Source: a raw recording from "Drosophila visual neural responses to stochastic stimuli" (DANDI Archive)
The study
The authors image neurons of the motion-detection circuit in the optic lobe of living fruit flies by two-photon microscopy during visual stimulation. They alter ion channel expression in single cell types to ask how the timing of excitatory and inhibitory inputs relates to the speed tuning of motion detection.

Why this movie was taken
It is one of many recordings of Mi1, a medulla neuron that excites the direction-selective T4 cells. This female is a control with no manipulation listed; other flies in the set carry RNAi against an ion channel in Mi1. Mi1 expresses GCaMP6f (brighter when calcium rises). There is one grayscale fluorescence panel. The clip is an excerpt (raw frames 8533-9312 of 10105), with 4 raw frames averaged per movie frame, about 0.31 s apart, for 59.69 s; times assume 13 Hz, although the series header says 3 Hz. Clip time starts at 0 s, not at the session start. Light smoothing and one fixed contrast are used. Frames appear already motion-corrected, which can leave black margins and jumps; bleaching is not corrected. Horizontal stripes or uniform flicker are probably stray stimulus light. The scale and the stimulus shown during this clip are not recorded. The clip was not chosen for its content and may be uneventful.

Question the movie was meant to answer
How does calcium in unmanipulated Mi1 neurons vary over time and between places during a visual-stimulus session?

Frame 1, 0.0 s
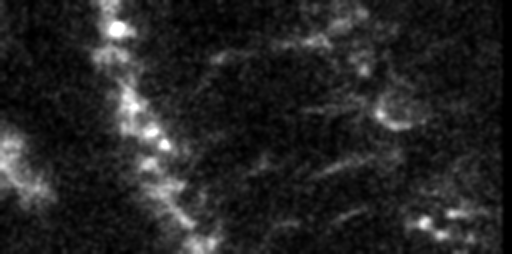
Mi1 neurons repeat once per column across the fly's medulla, so each samples roughly one point in visual space. Other work shows that L1 hyperpolarizes to light and that its glutamate, acting through GluClα chloride channels, inhibits Mi1, so Mi1 calcium rises when light increases; GABA receptors also contribute, so L1 is not the only inhibitory route (PMC6845231). Mi1 is one of the main inputs to T4 dendrites in layer M10 (PMC5435463), where its timing relative to other inputs helps set speed tuning. This control fly shows how calcium behaves when Mi1's ion channels have not been manipulated.

Mi1 arbors from several columns line up as one slanting, lumpy layer. Thin neurites leave it, roughly one per column, and run to a sparser parallel row of arbors: a bright cup around a dim centre and a hairpin-shaped far cluster. Mi1 has dendrites in M1 and M5 and outputs in M9/10 (PMC6845231), so the dense layer is probably M9/10 and the sparse row M5. The cup could be mistaken for a cell body around a dark nucleus, but it sits on a neurite within the arbor row. A diffuse patch on the other side of the dense layer has no visible neurite, and its identity is open.

GCaMP6f is brightest in a few varicosities and weak in neurites, through calcium, indicator amount or focus. One frame gives no baseline.

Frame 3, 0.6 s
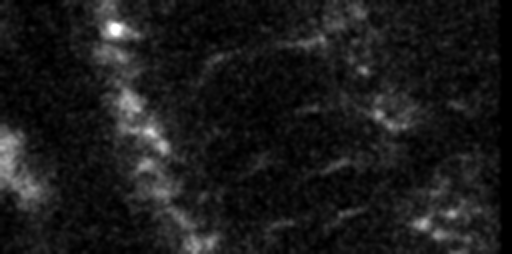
Calcium in Mi1 arbors of neighbouring columns is probably falling together. GCaMP6f in the dense layer loses nearly 40% of its signal above background by 0.6 s, in two steps of similar size. In other work GCaMP6f decays over a few hundred milliseconds, so the speed fits arbors relaxing after excitation or coming under renewed inhibition from L1. Without the stimulus record, neither cause can be assigned.

The loss is uneven but widespread. The lower arbors lose about half, the paired mid-layer varicosities and the cup-shaped arbor about a third, and the separate patch nearly a quarter. The varicosity at the layer's upper end also falls by about a fifth, and clipping at the start hides part of its loss. Every site loses signal, so these two steps alone do not exclude a shared cause such as a change in focus or collected light, although unequal losses fit poorly with a uniform loss of light. The neurites and the cup also change in sharpness, so tissue movement could account for part of the dimming.

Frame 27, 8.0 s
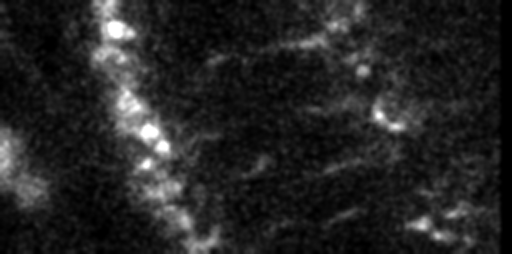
Mi1 calcium peaks briefly, spends about 5 s in a low state broken by one transient, and then climbs to a high shared by all the arbors. GCaMP6f in the dense layer jumps back at 1.2 s, when the paired mid-layer varicosities are nearly as bright as they become at 8.0 s, and collapses by 1.8 s. It doubles within one frame at 3.1 s, is faintest near 4.0-4.3 s, and reaches its highest level so far at 8.0 s. Recovery argues against bleaching. A stimulus shared by many columns could drive these swings, but it was not recorded.

Columns are not identical. At 3.1 s the upper-end varicosity and the large arbor above the pair gain most, while the separate patch continues a smooth decline that began at 0 s. The final rise is staggered: the lowest arbor and the far cluster brighten by 6.5 s, about a second before most of the mid-layer. Different visual inputs or focus could separate them.

The cup-shaped arbor closes into a ring at 1.8 s and is a bright crescent at 8.0 s, so small focal movement contributes too.

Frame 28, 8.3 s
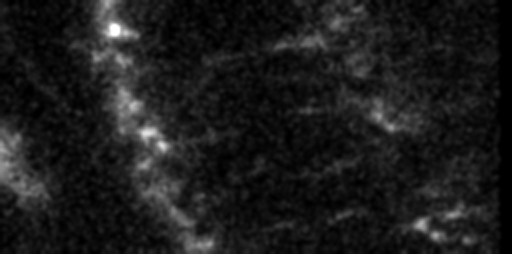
Calcium in the Mi1 arbors probably falls again, ending the peak seen at 8.0 s. Within one 0.3 s step the dense layer loses about 40% of its GCaMP6f signal above background, in the paired varicosities, the large arbor above them and the small varicosity below, so several neighbouring columns decline together. The pair was partly saturated at 8.0 s, so its true loss may be larger. The speed fits GCaMP6f decay after Mi1 excitation ends or inhibition returns, if the assumed 13 Hz timing holds.

The fall is graded across the tissue. The upper-end varicosity loses nearly 30%, also underestimated because of saturation, while the separate patch, far cluster and lowest arbor lose about a fifth to a quarter. That unequal loss fits poorly with a uniform drop in light. The cup-shaped arbor in the second layer falls as steeply as the mid-layer, as expected if both levels of the same columns follow one signal. It also blurs into an oblique streak while the compact spot near it nearly vanishes, so tissue movement probably adds to the dimming.

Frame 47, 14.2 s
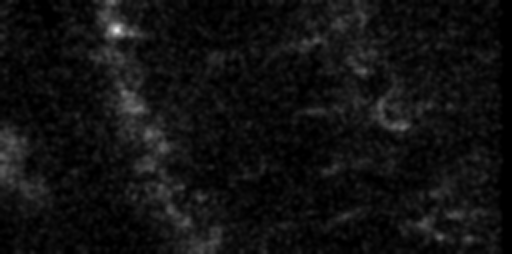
Mi1 calcium stays in a fluctuating high state until 11.7 s, then collapses and ends low. GCaMP6f in the dense layer peaks at 8.6, 9.8, 10.5 and 11.7 s with partial falls between. It then loses more than half its signal above background in one 0.3 s step, the steepest drop so far. A small transient near 12.9 s interrupts the decline, and 14.2 s is the faintest point yet. The sequence of a brief mid-layer peak followed by collapse also occurred at 1.2-1.8 s, about 10 s earlier, so a repeating visual stimulus may be driving it. Recovery between falls argues against steady bleaching.

The separate patch and the far cluster dim more smoothly from about 11 s, before the last mid-layer peak, so the high state does not end everywhere at once.

Faint stripes from stray stimulus light, also present during the earlier low, disappear for most of the high state and return near 11 s. The low state therefore cannot simply be equated with darkness. The cup-shaped arbor's rim stays defined at 14.2 s, so focus is not simply lost there, though it may differ elsewhere.

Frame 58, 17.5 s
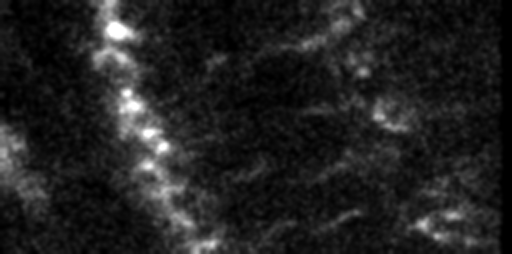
Mi1 calcium stays low until about 16.6 s and then rises across many columns. GCaMP6f in the dense layer is faintest at 14.5-15.1 s, flickers weakly, doubles within one step at 16.9 s, and climbs further by 17.5 s. The low state began at 12.0 s and so far outlasts the indicator's usual decay, which means Mi1 drive was held low. The rise comes about 10 s after the previous one and again as the stray-light stripes fade, so it probably follows a repeating stimulus. Stripes mark light that changes during a scan, not whether the screen is brighter, so release from L1 inhibition by a light increase remains a guess.

Recovery is staggered as it was near 6.5-7.4 s: the lowest arbor has clearly brightened by 16.3 s, before the mid-layer. By 17.5 s the upper-end varicosity, the arch below it and the mid-layer varicosities stand out, while the separate patch gains less.

The upper neurite and the cup-shaped arbor brighten along with the dense layer. That fits calcium rising throughout the same cells, but sharper neurites at 17.5 s mean movement may add to the gain.

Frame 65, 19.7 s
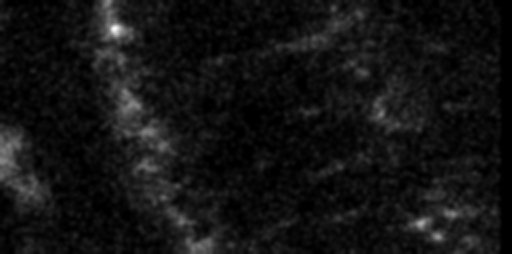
Mi1 calcium fluctuates downward from the 17.5 s high and then drops steeply by 19.7 s. GCaMP6f in the mid-layer arbors stays high until 18.2 s, dips at 18.5 s, recovers strongly at 18.8 s, and sags through 19.4 s. About half of the layer's remaining signal above background is then lost in one 0.3 s step, leaving the paired varicosities barely above their neighbours. Excitation therefore probably came in bouts rather than waning smoothly. The last drop fits excitation ending or inhibition returning, though neither can be assigned without the stimulus record.

The separate patch falls less, by a little over a quarter in the last step, and the far cluster by less still, so a uniform loss of light fits poorly. The patch's slower, smaller changes may reflect inputs from another part of visual space, a different focus, or a structure that is not the same kind of arbor.

The cup-shaped arbor's rim and several neurites also fade at 19.7 s. They may share the calcium fall, but axial movement could exaggerate it.

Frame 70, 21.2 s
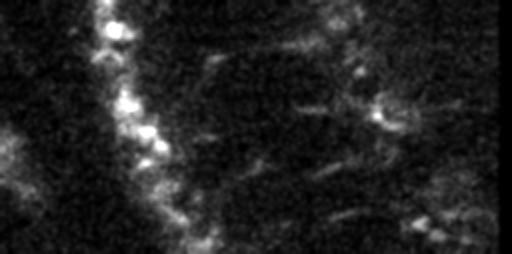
Mi1 calcium dips once more and then rises steeply in many columns. GCaMP6f in the dense layer shows a small bump at 20.0 s, is faintest at 20.6 s, doubles by 20.9 s and doubles again by 21.2 s. Two successive 0.3 s steps are fast for GCaMP6f and suggest sudden excitation. The peak comes about 10 s after the brief one at 11.7 s and near the return of the stray-light stripes, so a stimulus transition may trigger it. Whether that transition brightens or darkens the screen is unknown.

The rise is strongest in the upper-end varicosity and mid-layer arbors, including the pair, several of which saturate. The far cluster, the lowest arbor and the separate patch also rise from 20.6 s, but much less, and most of the patch's gain is present by 20.9 s. The mid-layer is therefore added to a broader, shared rise rather than opposed by other sites.

Focus remains an alternative for part of the gain: an arch-shaped process below the upper varicosity, several neurites and the cup-shaped arbor's rim all sharpen as the layer brightens.

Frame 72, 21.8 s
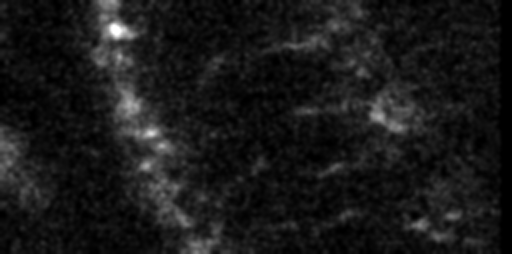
Mi1 calcium probably falls straight after the 21.2 s peak, making this a brief transient. GCaMP6f in the dense layer keeps about 70% of its signal above background in each of the next two 0.3 s steps, halving in roughly 0.6 s. A constant fractional loss is what indicator decay after a short excitation would give. As at 1.2 and 11.7 s, a brief mid-layer peak is followed by a collapse, so the same stimulus transition may be repeating.

The fall is shared. The large arbor and both members of the pair lose similar fractions by 21.5 s; the pair's upper member only looks steadier because it started saturated and remains partly so. The upper-end varicosity dims too. The far cluster loses about half its signal by 21.8 s and the separate patch about 30%, so activity is ebbing across the field.

Movement also contributes: the arch breaks into two faint patches, and the small varicosity below the pair smears at 21.5 s. Yet the cup-shaped arbor shows a fuller ring at 21.8 s and its neurite stays distinct, so a general loss of focus fits poorly.

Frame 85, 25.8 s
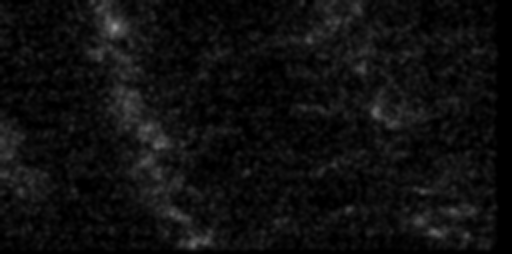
Mi1 calcium drops to a low state, is interrupted by two brief transients, and falls low again. GCaMP6f in the dense layer is dim from 22.2 to 23.1 s, peaks at 23.7 s, returns nearly to its low by 24.3 s, peaks more weakly at 24.9 s, and fades to another trough by 25.8 s. Each transient lasts under a second and stays well below the 21.2 s peak, so they look like short, weak excitations rather than one prolonged rise. Stray-light stripes are present during this low, as in the previous ones, so the transients may be responses to a flickering or changing stimulus.

The transients are strongest in the upper and mid-layer arbors and in the cup-shaped arbor of the second layer. The separate patch and far cluster rise only slightly and remain close to their lowest levels. Different inputs could cause this, as could weaker excitation falling below what those dimmer sites can show.

The cup-shaped arbor rises and falls with the mid-layer at both transients. Shared calcium within the same columns fits, but a brief focal change would also move both together.

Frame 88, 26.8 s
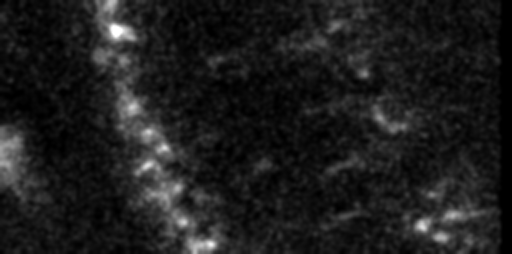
Mi1 calcium reaches another trough and then rises across nearly all the arbors in view. GCaMP6f is faintest at 26.2 s, begins to recover by 26.5 s and climbs most steeply in the layer by 26.8 s. The rise follows those near 6.5-7.4 s and 16.3-16.9 s by about 10 s each, and again the stray-light stripes fade as it begins. A repeating stimulus is the simplest explanation; L1 disinhibition by a light increase could mediate the rise, but the light's direction is not recorded.

The arbors do not recover in step. The lowest arbor and the far cluster climb by 26.5 s and are fully bright at 26.8 s, whereas the large mid-layer arbor and the pair are then still well short of their 21.2 s peak. The same order appeared in the two earlier rises, so columns may be excited in sequence along the layer. The separate patch rises with them.

Movement is an alternative for part of this, because the cup-shaped arbor's rim nearly vanishes at 26.2 s and returns as a crescent while the arbors sharpen. A chance focal drift would not be expected to repeat with the same order and interval.

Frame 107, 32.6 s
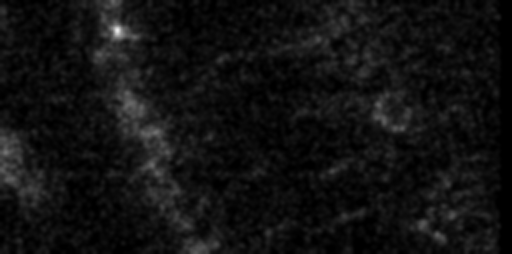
Mi1 calcium stays in a fluctuating high state until 31.4 s and then collapses to a low by 32.6 s. GCaMP6f in the dense layer dips at 27.7 s, is high at 28.6-28.9 s and 29.8 s, sags to 30.5 s, and peaks again at 31.4 s, when the pair is brighter than at any earlier point in this interval. Over 40% of the signal above background is then lost in one 0.3 s step. The decline is therefore not gradual: excitation came in bouts, and the final fall is about as fast as GCaMP6f can report. The last peak comes about 10 s after that at 21.2 s and is again followed by collapse as stray-light stripes return.

The end is staggered. The lowest arbor and the far cluster have lost much of their 26.8 s brightness before the pair's last peak, and the separate patch is already falling at 31.4 s. The lower columns seem to enter and leave the high state first.

The cup-shaped arbor peaks with the pair at 31.4 s and is a faint, nearly complete ring at 32.6 s. Its focus is not simply lost, although a focal shift may deepen the low.

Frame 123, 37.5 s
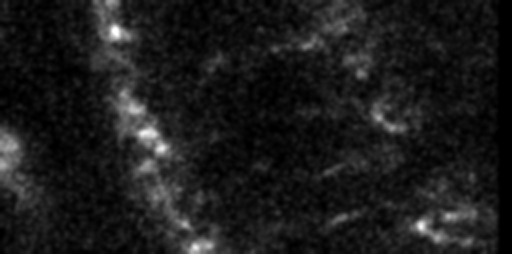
Mi1 calcium stays low for about 4 s, broken by brief transients, and then rises. GCaMP6f in the mid-layer arbors, including the pair, peaks weakly at 33.5, 34.2, 35.1 and 36.0 s and sinks toward baseline between peaks, before the stronger rise at 37.5 s. These are separate excitations about a second apart rather than steps of one recovery. They occur while stray-light stripes are present, as in the 22-26 s low, so they may be responses to a changing stimulus with a weak net effect.

The separate patch stays flat near its lowest level through 36.0 s while the mid-layer flickers, and the far cluster shows only small bumps. Both then brighten by 36.6 s, together with the lowest arbor, about a second before the mid-layer. This repeats the order and the roughly 10 s interval of the earlier rises, so the patch is not opposing the layer; it joins the slow rise but shows little of the fast flicker.

The cup-shaped arbor is nearly complete at 32.6 s, a crescent later, and blurred at 36.6 s, and the far cluster resolves into a hairpin by 37.5 s. Focus shifts may therefore exaggerate some changes.

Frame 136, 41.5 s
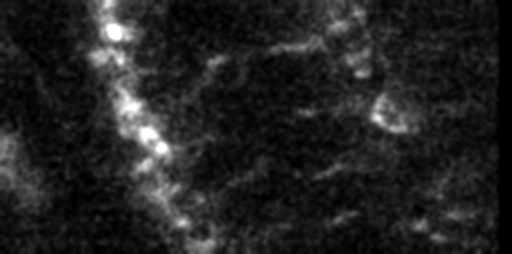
Mi1 calcium stays in a fluctuating high state that ends in a second strong mid-layer peak. GCaMP6f in the upper-end varicosity and mid-layer arbors is high at 38.2-38.5 s, drops by 38.8 s, sags to 39.7 s, rebounds at 40.0 s, and falls to a short low at 40.6 s. It then climbs from 40.9 s and more than doubles, saturating several arbors at 41.5 s. Bouts of excitation, each lasting about a second, could produce this pattern. The 41.5 s peak follows those at 11.7, 21.2 and 31.4 s at intervals of about 10 s, so it is probably tied to a repeating stimulus transition.

The last rise is local to the upper and mid-layer arbors and the cup-shaped arbor. The far cluster and the lowest arbor are already below their 40.0 s levels, and the separate patch has slipped from its high. As in the previous cycle, some sites leave the high state before the mid-layer makes its final peak.

The cup-shaped arbor's rim and the neurites also sharpen at 41.5 s. They belong to the same columns and may share the calcium rise, but a return to one focal depth could inflate it.

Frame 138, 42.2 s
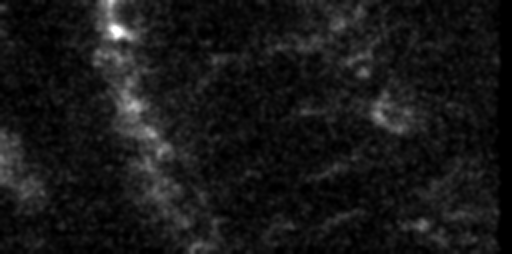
Mi1 calcium probably falls straight after the 41.5 s peak, so that rise was brief, like the one at 21.2 s. GCaMP6f in the dense layer keeps under 60% of its signal above background by 41.8 s and a little over 40% by 42.2 s, as expected if indicator decay follows a short excitation. The same brief peak and collapse closed the high states near 11.7, 21.2 and 31.4 s, so the ending probably repeats with the stimulus. Returning L1 inhibition could end the excitation, but the movie does not show it.

The fall is shared across the field. The pair and lower arbors sink close to the surrounding layer, the far cluster loses over a third of its signal, and the separate patch declines at both steps, losing about 30%. The upper-end varicosity dims as well, although part of it remains saturated. A shared end to excitation fits this, and unequal losses fit less well with a uniform loss of light.

Movement also contributes: the pair's upper member smears sideways at 41.8 s, and the cup-shaped arbor becomes a fainter, fuller ring while the upper neurite fades.

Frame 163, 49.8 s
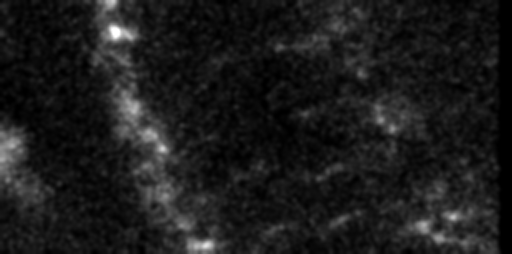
Mi1 calcium sinks to one of its lowest shared levels, flashes once at 45.2 s, and later returns to a high state. GCaMP6f in the dense layer falls by 43.1 s and is lowest near 44.6 s. It then jumps almost threefold above background within one frame at 45.2 s, mainly in the large mid-layer arbor and the pair, and is largely gone one frame later. That is a brief excitation within the low period; the separate patch and far cluster barely respond.

The sustained recovery starts elsewhere. The patch, far cluster and lowest arbor brighten by 46.2-46.5 s as stray-light stripes fade, whereas the mid-layer reaches high peaks only at 48.0 and 48.6 s. This keeps the roughly 10 s spacing and the order of earlier rises, so a repeating stimulus is likely, with columns reached in sequence or driven differently.

By 49.8 s the mid-layer arbors, including the pair, have partly declined and begun to recover, while the patch, the lowest arbor and the far cluster hold their signal, so this dip is local rather than a uniform loss of light. The cup-shaped arbor and neurites follow the mid-layer highs and lows, so focus could exaggerate them.

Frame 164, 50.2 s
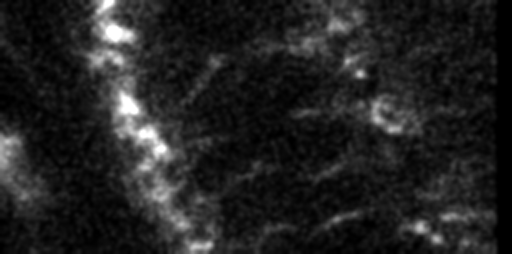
Mi1 calcium probably rises sharply again in the layer, reversing the local dip before 49.8 s. Within one 0.3 s step, GCaMP6f nearly doubles above background and saturates in the large mid-layer arbor and both members of the pair; the upper-end varicosity grows too. This is fast enough for indicator loading during a sudden excitation. It fits the bouts about a second apart that have marked this high state since 48.0 s. L1 disinhibition could underlie a bout, but the stimulus is unknown.

The gain is local. The lower arbors brighten less, the separate patch rises by about a tenth, and the lowest arbor and far cluster slip slightly. These sites were already high at 49.8 s, so they may be holding a steady drive while the mid-layer flickers.

A shift in focus is an alternative for part of the rise: the arch below the upper varicosity reappears, several neurites emerge from background and the cup-shaped arbor's rim sharpens. However, the neurites and cup belong to the same columns and would also brighten with calcium, and the patch does not dim as it would if one depth were simply exchanged for another.

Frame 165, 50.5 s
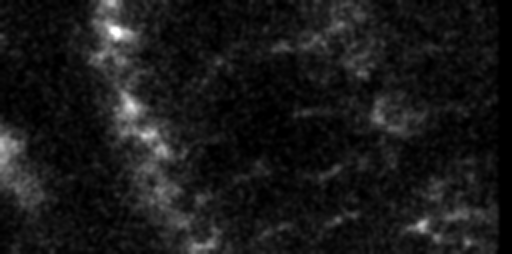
Mi1 calcium probably falls straight after the 50.2 s peak. Within one 0.3 s step, the dense layer loses over 40% of its GCaMP6f signal above background and drops below saturation in the large mid-layer arbor and both members of the pair; the arch and lower arbors dim too. That speed fits indicator decay after a short excitation. The peaks at 21.2 and 41.5 s fell similarly fast, but there the far cluster and separate patch were also leaving their high states. Here both lose only about an eighth and remain near their recent highs, so a bout probably ends while slower drive continues.

The upper-end varicosity shrinks to a smaller saturated core, and the lowest arbor loses nearly a third. The unequal losses make a uniform loss of light unlikely. L1 inhibition returning in some columns could end the bout, but the movie does not show it.

The cup-shaped arbor blurs, the upper neurite almost vanishes and the compact spots near the cup fade, although other neurites persist. A small focal shift may therefore enlarge the fall without explaining all of it.

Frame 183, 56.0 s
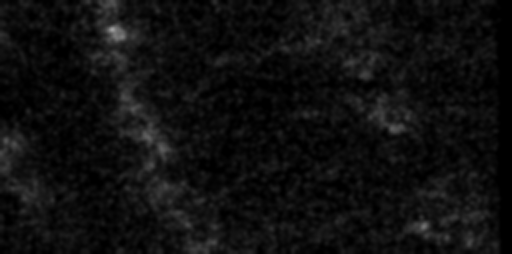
Mi1 calcium makes one more strong peak and then collapses into a low period broken by two brief transients. At 51.4 s GCaMP6f saturates in the large mid-layer arbor, the pair and the upper-end varicosity, about 10 s after the 41.5 s peak, so this is probably the same closing event of a repeating cycle. The layer then falls steeply by 52.0 s as stray-light stripes return. It peaks weakly near 53.5 s and 54.8 s, and is faintest at 56.0 s. Short, weak excitations within a low state fit better than one stepwise decline.

The transients differ between columns: at 53.5 s both members of the pair stand out while the large arbor is already fading, whereas at 54.8 s the large arbor is at least as bright as they are. Unequal drive is likely, though focus could help. The separate patch and far cluster stay low through both.

From 52.3 to 53.5 s the cup-shaped arbor stays bright while most of the dense layer is dim, so that low is not simply lost light. By 56.0 s the cup, neurites and most arbors are all faint, so reduced focus or collected light may deepen the final low.

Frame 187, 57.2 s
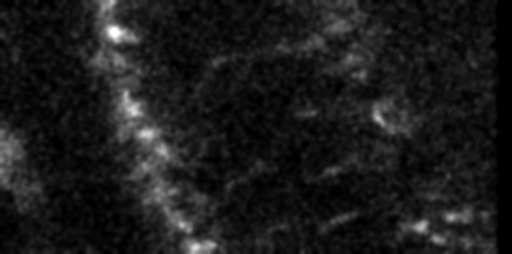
Mi1 calcium passes through its trough and then climbs for about 0.9 s in every arbor in view. The low in the mid-layer deepens at 56.3 s, and GCaMP6f there rises at each step to 57.2 s. The indicator can load faster than this, as at 21.2 s, so excitation probably builds gradually. Stray-light stripes fade as the rise begins, about 10 s after the recovery that started near 46.2 s, which again points to a repeating stimulus. Waning L1 inhibition could mediate the rise, but the polarity of the light change is unknown.

Columns differ in timing. The lowest arbor and the far cluster are already brighter at 56.3 s, while the mid-layer is still falling, and they have made essentially all their gain by 56.9 s. The separate patch makes most of its gain by then, and the large arbor and the pair are still climbing at 57.2 s. The same order appeared in each earlier recovery, so this is unlikely to be a chance effect of arbors entering focus.

The cup-shaped arbor and several neurites also emerge from near background. They may share the calcium rise, although recovering focus or collected light could exaggerate it.

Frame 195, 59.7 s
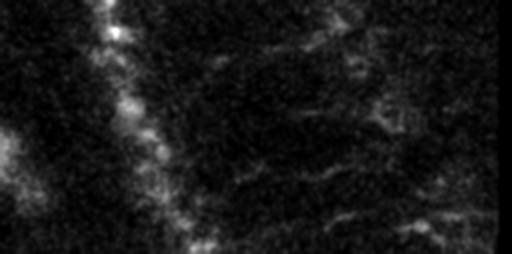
Mi1 calcium reaches a high state with two peaks, dips for about a second, and is recovering as the clip ends. GCaMP6f in the dense layer continues upward to 57.8 s, when the large mid-layer arbor and the pair are about as bright as at 48.0 s. It sags at 58.2 s, peaks again at 58.5 s mainly in the pair, drops within one 0.3 s step by 58.8 s and is lowest at 59.1 s. It then regains signal at 59.4 and 59.7 s, chiefly in the large arbor and the arch. These bouts resemble the fluctuations within earlier high states, which lasted roughly 5 s, so the clip probably ends before this one is over. Varying excitation against L1 inhibition could produce the bouts, but the stimulus is unknown.

The separate patch peaks at 58.2 s and loses only about a quarter of its signal during the layer's drop of some 40%, so uniform loss of light is unlikely. The lowest arbor changes little.

The cup-shaped arbor fades from 58.8 s and stays weak at 59.7 s, although several neurites sharpen and the far cluster changes from compact spots into thin processes. A focal shift therefore probably contributes to the last changes.

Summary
Mi1 neurons repeat once per medulla column. In other work, light increases hyperpolarize L1 and relieve its GluClα-mediated inhibition of Mi1, with GABA receptors also contributing (PMC6845231), and Mi1 then drives T4. Here GCaMP6f reports probable calcium changes in a dense layer of Mi1 arbors, probably M9/10, and in a sparser parallel row joined to it by neurites, probably M5. The bright cup that resembles a cell body is more likely an arbor in that second row. Signal alternated between shared high and low states about every 10 s. Recoveries began near 6.5, 16.3, 26.5, 36.3, 46.2 and 56.3 s, and high states collapsed after brief mid-layer peaks at 1.2, 11.7, 21.2, 31.4, 41.5 and 51.4 s. Shorter transients, about a second apart, rode on both states; the one at 45.2 s nearly tripled the layer's signal in one frame. The clip ended within a high state. Repeated recovery argues against bleaching as the main cause. The cup, neurites and arbors also changed sharpness, so axial movement may exaggerate many swings, but a cycle repeating six times in the same order is more likely stimulus-driven.

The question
The movie answers partly. Over time, Mi1 signal follows a roughly 10 s cycle, with faster bouts inside it. Between places, the change is mostly shared but not simultaneous: the lowest arbor and far cluster rise first and fade first, while upper and mid-layer arbors and the cup flicker most and peak last. The separate patch follows the slow cycle with little of the fast flicker; it does not consistently oppose the layer. Faint stripes from stray stimulus light appear during the low states and fade during the highs, so the cycle is probably locked to the stimulus. Stripes show light changing within a scan, not mean brightness, so the movie does not show whether Mi1 rose to brighter or darker light. Without the stimulus record, a calcium-independent reference or certain timing, it cannot establish light polarity, speed tuning or true calcium amplitudes.

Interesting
1. Calcium was low while stray-light stripes were present and high while they were absent, in every cycle. The striped epochs may be a flickering or stochastic stimulus that drives Mi1 weakly overall, alternating with a steadier screen. Confidence that the cycle is stimulus-locked is fairly high, since stripes also recur about every 10 s in another control and in flies with RNAi against slowpoke or para; confidence in the interpretation is low. Aligning frames to the stimulus log would settle it.

2. The order of recovery repeated: the lowest arbor and far cluster led the mid-layer by up to about a second (6.5, 16.3, 26.5, 36.6, 46.2 and 56.3 s) and faded earlier. A stimulus reaching columns in sequence, or different receptive fields, could explain this. Confidence in the order is moderate to high, in the cause low. Receptive-field mapping of each column would test it.

3. The brief mid-layer peak that closes each high state comes near the return of the stripes. It may be a response to the stimulus transition, or a stimulus-locked movement of the fly that brings the layer into focus. Confidence is moderate that it is time-locked and low on the cause. Volumetric imaging with a calcium-independent red marker, using unaveraged frames, would separate these.

